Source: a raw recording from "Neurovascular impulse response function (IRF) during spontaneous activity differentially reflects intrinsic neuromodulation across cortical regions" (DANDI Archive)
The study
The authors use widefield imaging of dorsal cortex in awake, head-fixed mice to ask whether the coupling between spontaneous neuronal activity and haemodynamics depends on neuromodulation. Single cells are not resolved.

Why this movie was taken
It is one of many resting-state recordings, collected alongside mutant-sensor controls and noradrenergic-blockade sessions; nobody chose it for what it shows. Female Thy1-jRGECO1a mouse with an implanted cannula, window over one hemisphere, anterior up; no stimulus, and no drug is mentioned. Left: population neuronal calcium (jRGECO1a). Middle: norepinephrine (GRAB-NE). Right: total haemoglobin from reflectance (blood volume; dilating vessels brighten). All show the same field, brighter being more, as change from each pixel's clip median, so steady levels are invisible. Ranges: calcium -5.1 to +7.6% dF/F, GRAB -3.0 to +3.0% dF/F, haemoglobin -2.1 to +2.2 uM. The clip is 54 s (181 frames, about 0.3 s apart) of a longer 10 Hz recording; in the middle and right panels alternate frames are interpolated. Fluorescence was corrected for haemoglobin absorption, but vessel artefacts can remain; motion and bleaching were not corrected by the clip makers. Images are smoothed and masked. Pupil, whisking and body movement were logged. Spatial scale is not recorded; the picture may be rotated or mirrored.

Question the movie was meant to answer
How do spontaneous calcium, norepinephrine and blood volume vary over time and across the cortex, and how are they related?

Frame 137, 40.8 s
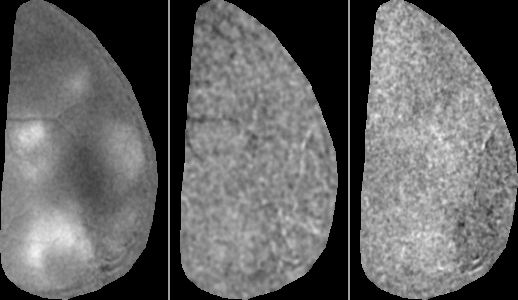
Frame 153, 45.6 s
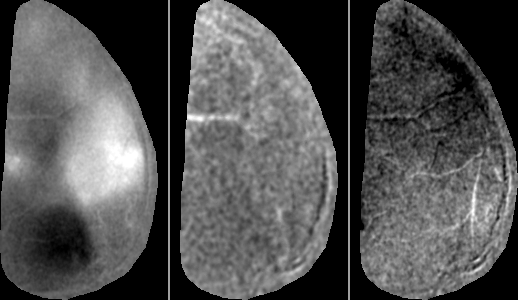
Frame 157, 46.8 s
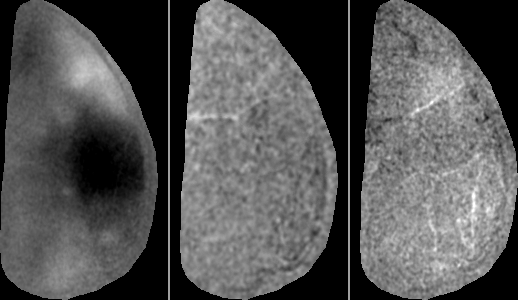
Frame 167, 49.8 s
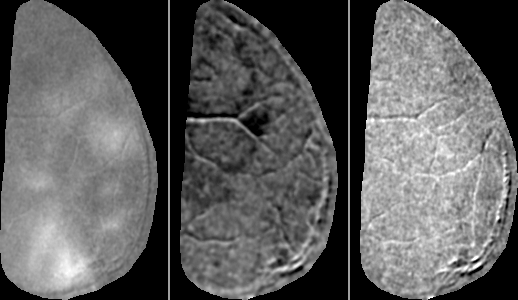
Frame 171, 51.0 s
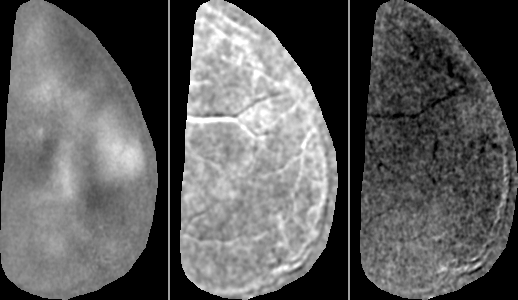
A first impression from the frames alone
A whole lateral arterial tree fills as a unit, switching from dark to bright in about 1.2 s, then outlasts the tissue it crosses. Seen: the lateral trunk is dark at 43.2 s. By 44.4-45.0 s the trunk and its medial-running branches are uniformly bright. Parts remain bright at 45.6-46.8 s while anterior tissue drains and lateral neurons fall silent. The midline vessel is dark during filling. The branches cross central cortex that is quiet in calcium. Inference: one pial arterial territory dilates as a unit, through conducted endothelial signalling, upstream control or passive pressure, rather than branch by branch from local activity. Blood volume over the tree and over parenchyma would then be two different signals.

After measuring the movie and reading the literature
Surface arteries of one territory fill together
Twice in 54 seconds of one resting mouse recording, a branching artery-like tree on the brain surface gained blood along much of its length, once staying visible after the surrounding tissue had dimmed; the cause is untested, and similar spread along surface arteries is already known.

What could not be tested comes first: vessel diameter, the order of filling and the cause. The clip gives real haemoglobin frames only every 0.6 s, it was not registered, and the source paper was not found, only its record.

What is seen is a branching, artery-like vessel whose blood content rises at about 44 s. All 8 traced segments rise at least 3 robust SD above their earlier scatter, against 1.7 for the midline stem. At 45.6 s, a frame not used to trace the tree, its contrast is 0.65 uM, while 125 displaced copies never exceed 0.19. Tissue blood volume drops at that time but the trunk stays bright, so 'outlasts the tissue' is right. The same tree was bright at 12-18 s, less completely: 2 episodes in 54 s.

Much of the sudden switch is a field-wide rise of 1.2 uM. Sampling every 0.6 s could alias breathing or heartbeat into that jump, and interpolation smooths it; it is less likely to make tree contrast lasting several real samples. Subtracting the clip median means 'dark' is only relative. The midline vessel's darkness is a motion edge. Twigs appear one sample before the trunk, yet 6 of 8 half-rises agree within 0.14 s.

Local activity is the usual cause, but the evidence is mixed. Calcium rose under several branches at 41.1-41.7 s, then was low there until filling, as the first reader said. Averaged over the territory, 9 of 13 calcium peaks had no clear tree response, 3 of the 4 others belong to the first episode, and the fourth followed the onset of the second. The best calcium fit, r 0.52, is matched by 9% of shifted controls.

In the same mouse under noradrenergic blockade, 6 of 6 segmented lateral branches were bright together, and 4 of them had strong calcium beneath 2.4 s before the peak; a later 9% calcium rise under one was not followed. That mask was chosen on the event, and brain-motion edges dominate that movie. Four of the five other movies were not tested for trees.

I infer territorial dilation (about 80%). Activity-triggered dilation conducted to the trunk is the leading cause, at about 45%, with vasomotion or upstream control close behind at 35%. Retrograde dilation of pial arteries is already measured in awake mice (PMC7481125), and overlapping onsets are reported (PMC8270975); what is left is a spontaneous example in one animal. Registered 10 Hz data over the full recording would decide order and calcium dependence.

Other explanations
(a) Vasomotion or upstream/pressure change, weakly tied to local calcium: about 35%. For: 9 of 13 calcium peaks without response and none preceding the 43.8 s event; roughly 10 s oscillation of a posterior vessel branch in the blockade movie (PC4). Against a purely systemic cause: field-wide peaks at 7.8 and 33.6 s leave the tree dark. (b) Motion or focus: about 10%. For: motion edges lead PC1 in the main and both same-mouse movies, 53% of high-pass variance in the blockade movie, so the brain moved although the body was still; body movement is raised in the 44-46 s bin; some profiles are asymmetric. Against: mostly single cores over several samples; tree-movement r 0.16 at zero lag, at most 0.27. Frame registration was not run. (c) Tissue brightening scaled by vessel sensitivity, or spectral error: about 10%. For: tree contrast correlates 0.46 with its flank. Against: 0.25 with global HbT, and it persists when tissue drops. (d) Norepinephrine: GRAB r at most 0.27 at any lag tried; one event seen under blockade. This does not exclude a role.

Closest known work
Nearest opened: PMC7481125: in awake mice stimulus-evoked total haemoglobin and dilation run retrogradely along pial arteries, about 1.6 mm/s by intrinsic imaging and 1.15 mm/s by OCT. Same: HbT rise along a pial artery including its upstream part. Differs: evoked, averaged, direction resolved. Left as new here: only single spontaneous episodes, with concurrent calcium, in one mouse. PMC8270975 (opened): cortical arbor dilation onsets overlap and vary; pial dilation described as integrating retrograde signals from several penetrating arterioles. Differs: evoked, two-photon. PMC4922613 (opened): local and global haemodynamic components in awake mice; vessels and nearby pixels fit differently. Differs: no tree events. PMC11023696, PMC7758068: abstracts only. PMC4309064, PMC5187713, PMC3018836: tried, not in the open collection.

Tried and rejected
Not run: frame registration, vessel diameter, HbO/HbR, 10 Hz timing (not in the clip), correlations without both episodes, tree tests in 4 of 5 other movies. Strict distal-to-proximal spread: suggested at 43.8 s and by 2 late proximal/trunk segments, but 6 of 8 half-rises agree within 0.14 s at 0.6 s sampling. Movement or whisking by 2-s bins: tree-movement r at most 0.27, tree-whisking at most 0.38 (27 bins). Norepinephrine: r at most 0.27. Local calcium under each segment, lags 0-4.2 s: r at most 0.50, inconsistent lag. Calcium convolved with a response kernel: r 0.52, best kernel peaking early (0.6 s) and broad; 9% of circular shifts match it. PCA: leading components in same-mouse movies are motion edges; PC3 of the main movie is tree-like.

